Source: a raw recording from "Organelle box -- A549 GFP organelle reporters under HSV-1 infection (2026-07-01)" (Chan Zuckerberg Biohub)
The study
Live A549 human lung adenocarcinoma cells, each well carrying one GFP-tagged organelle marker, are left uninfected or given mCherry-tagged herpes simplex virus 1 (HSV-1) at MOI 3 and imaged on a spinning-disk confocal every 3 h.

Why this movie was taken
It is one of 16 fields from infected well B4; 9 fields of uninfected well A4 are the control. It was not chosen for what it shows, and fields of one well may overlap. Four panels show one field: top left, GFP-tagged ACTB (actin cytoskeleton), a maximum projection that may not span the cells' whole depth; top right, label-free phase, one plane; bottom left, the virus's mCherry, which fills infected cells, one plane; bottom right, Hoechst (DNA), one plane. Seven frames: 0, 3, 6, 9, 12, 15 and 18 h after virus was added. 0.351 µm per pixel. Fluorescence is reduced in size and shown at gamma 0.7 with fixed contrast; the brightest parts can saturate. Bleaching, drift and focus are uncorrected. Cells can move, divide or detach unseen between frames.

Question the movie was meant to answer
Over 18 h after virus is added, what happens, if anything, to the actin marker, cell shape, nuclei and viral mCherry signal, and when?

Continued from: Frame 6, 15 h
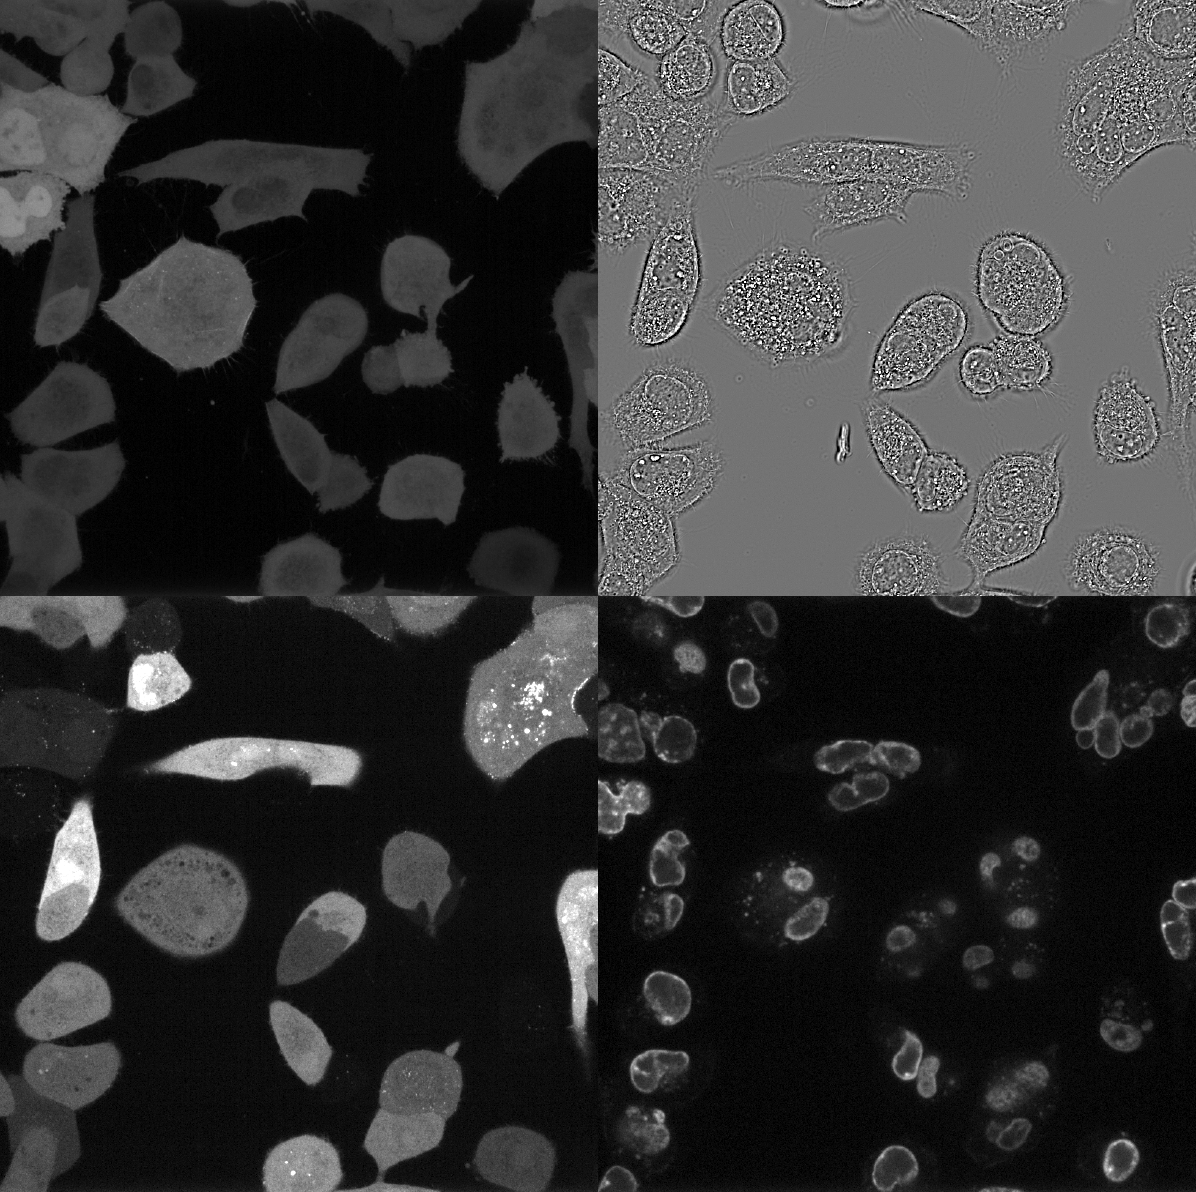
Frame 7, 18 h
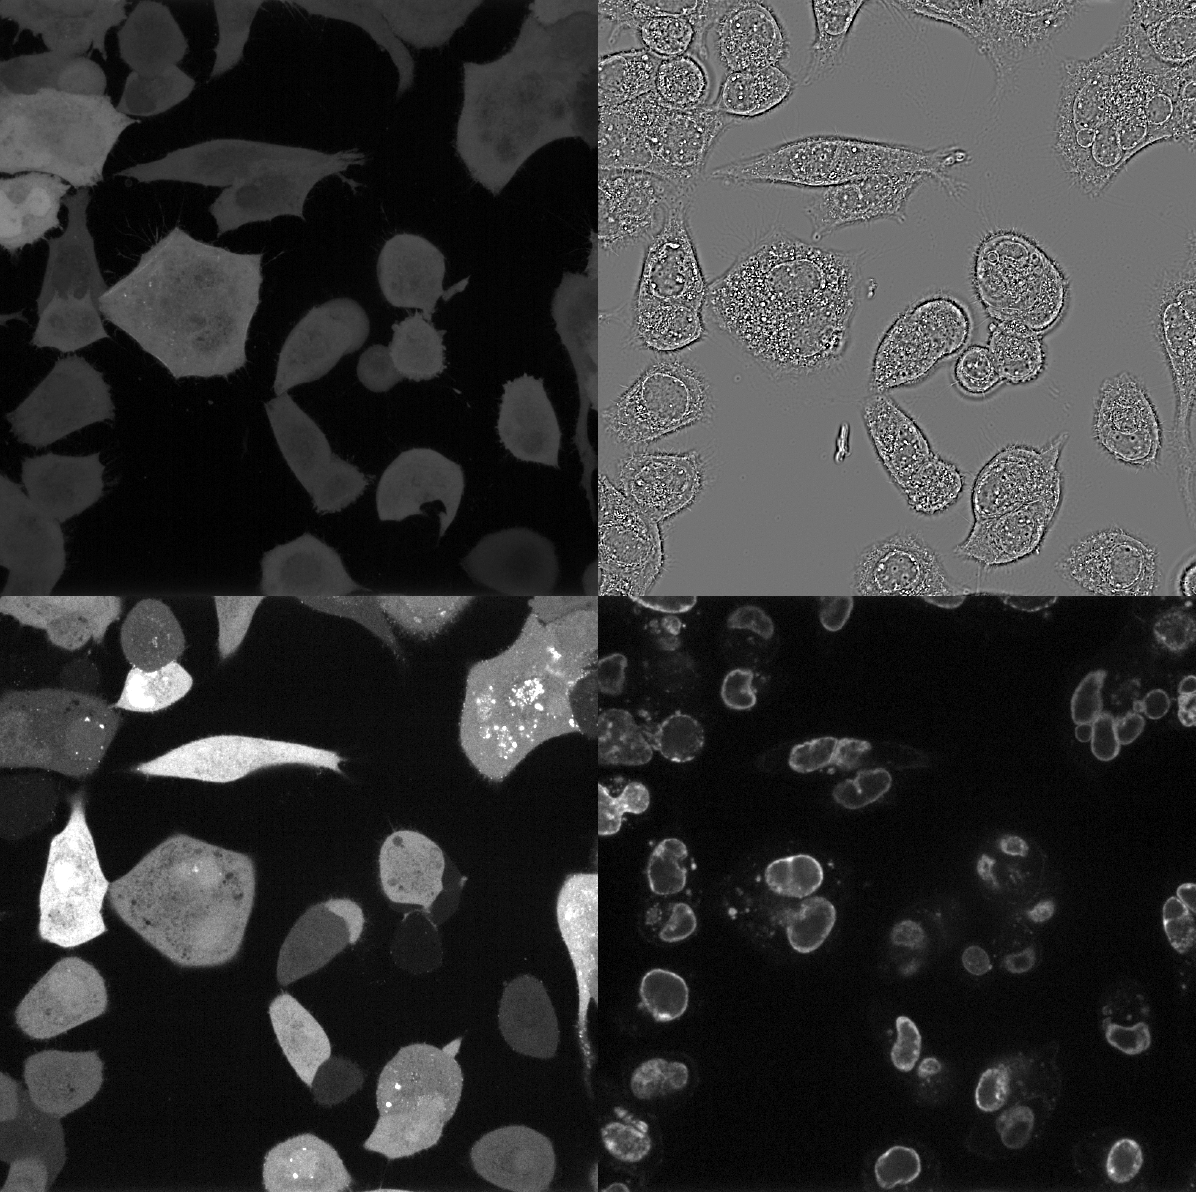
Viral protein synthesis continues and late cells are still joining: several small or spiky cells without clear mCherry at 15 h now have it. Both cells of the pair with GFP-bright nuclei have brightened diffusely. The upper one, a probable fusion product, still holds a textured nucleus beside a hollow one, so its two nuclei remain at different stages in what looks like shared cytoplasm.

The former brightest central cell has respread into a straight-edged polygon of about 1,900 µm², so infected cells can still rebuild adhesions and tension. Its two nuclei look larger, through flattening into the imaging plane or the nuclear swelling known in HSV-1 infection (PMC6832731); both are hollowed, with mCherry concentrated over them.

In the left teardrop pair the mCherry boundary has nearly vanished, though both cells are close to the display's ceiling. Their GFP-ACTB still differs about twofold, which favours separate cells converging in expression over fusion, since actin monomer would mix. The lower-right pair is still unequal in mCherry and the lowest cell has almost no GFP, so it too remains unfused, as does the central pair.

Chromatin rims persist, without mass lysis or detachment by 18 h.

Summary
Spread A549 cells depend on actin turnover and adhesion, while HSV-1 replicates its DNA and transcribes its genes in their nuclei. At 0–3 h the cells mostly remained a flat, ruffled island without mCherry, with one cell rounding by 3 h. By 6 h many had retracted and separated, leaving fine fibres, and cell cover fell from about 77% to 57%. Only one cell was clearly mCherry-positive, and its chromatin was ring-like. By 9 h cover was about 43%, about a dozen cells expressed mCherry unequally, and hollow-looking nuclei were common, probably because replication compartments had displaced host chromatin. The brightest central cell meanwhile lost its spread shape and most edge bundles. Viral protein rose steeply by 12 h and continued accumulating to 18 h as late cells joined. Some neighbours probably fused, at 6–9 h and 12–15 h, while other touching cells stayed separate. Shape change was partly reversible: the bright central cell re-extended by 15 h and was polygonal by 18 h despite strong mCherry. Most of the population stayed attached, without evident mass lysis, although unseen losses between frames remain possible.

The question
The movie largely answers this. The timing is clear: major retraction and actin rearrangement by 6 h, widespread mCherry and chromatin rims by 9 h, steep mCherry increase by 12 h, and continued expression with some respreading at 15–18 h. The 0, 6, 9 and 18 h frames show this best. Three uninfected fields spread to near-complete cover, kept textured chromatin and stayed mCherry-negative, so the retraction and rims go with infection. They share one well, so this is not independent replication. Actin was redistributed. GFP-ACTB also dimmed in some cells; probable fusion explains the sharpest drops, while bleaching and thickness prevent reading the rest as protein loss. Three-hour gaps, asynchronous infection and single-plane nuclei limit precise ordering.

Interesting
1. Retraction preceded strong reporter signal, then partly reversed in the bright central cell (about 2,900 µm² at 6 h, 1,100 at 9 h, 1,900 at 18 h). Early viral signalling might release adhesions temporarily, and viral pUL7–pUL51, known to stabilise focal adhesions in infected cells (PMC5215335), might help restore them. I am confident in the sequence, but not in the cause, and this cell may also have fused with a neighbour. UV-inactivated virus, with live paxillin and shorter intervals, would test it.

2. Cells appear to fuse at some contacts but not others. At upper right (9 h) and in the upper cell of the pair with GFP-bright nuclei (15 h), GFP-ACTB took an intermediate level; the latter also gained a hollow nucleus. The central, left teardrop and lower-right pairs kept their differences to 18 h. Confidence is moderate, since no frame catches the merger. Minute-scale imaging with a membrane marker, and mixed cells carrying two different cytoplasmic tags, would test it.

3. Coarse mCherry puncta grew in some cells, notably the large upper-right one. They could be lysosomal reporter or viral assemblies; their presence is clear, their identity uncertain. LAMP1 and capsid staining, with a lysosomal inhibitor and an unlabelled-virus control for autofluorescence, would separate these.

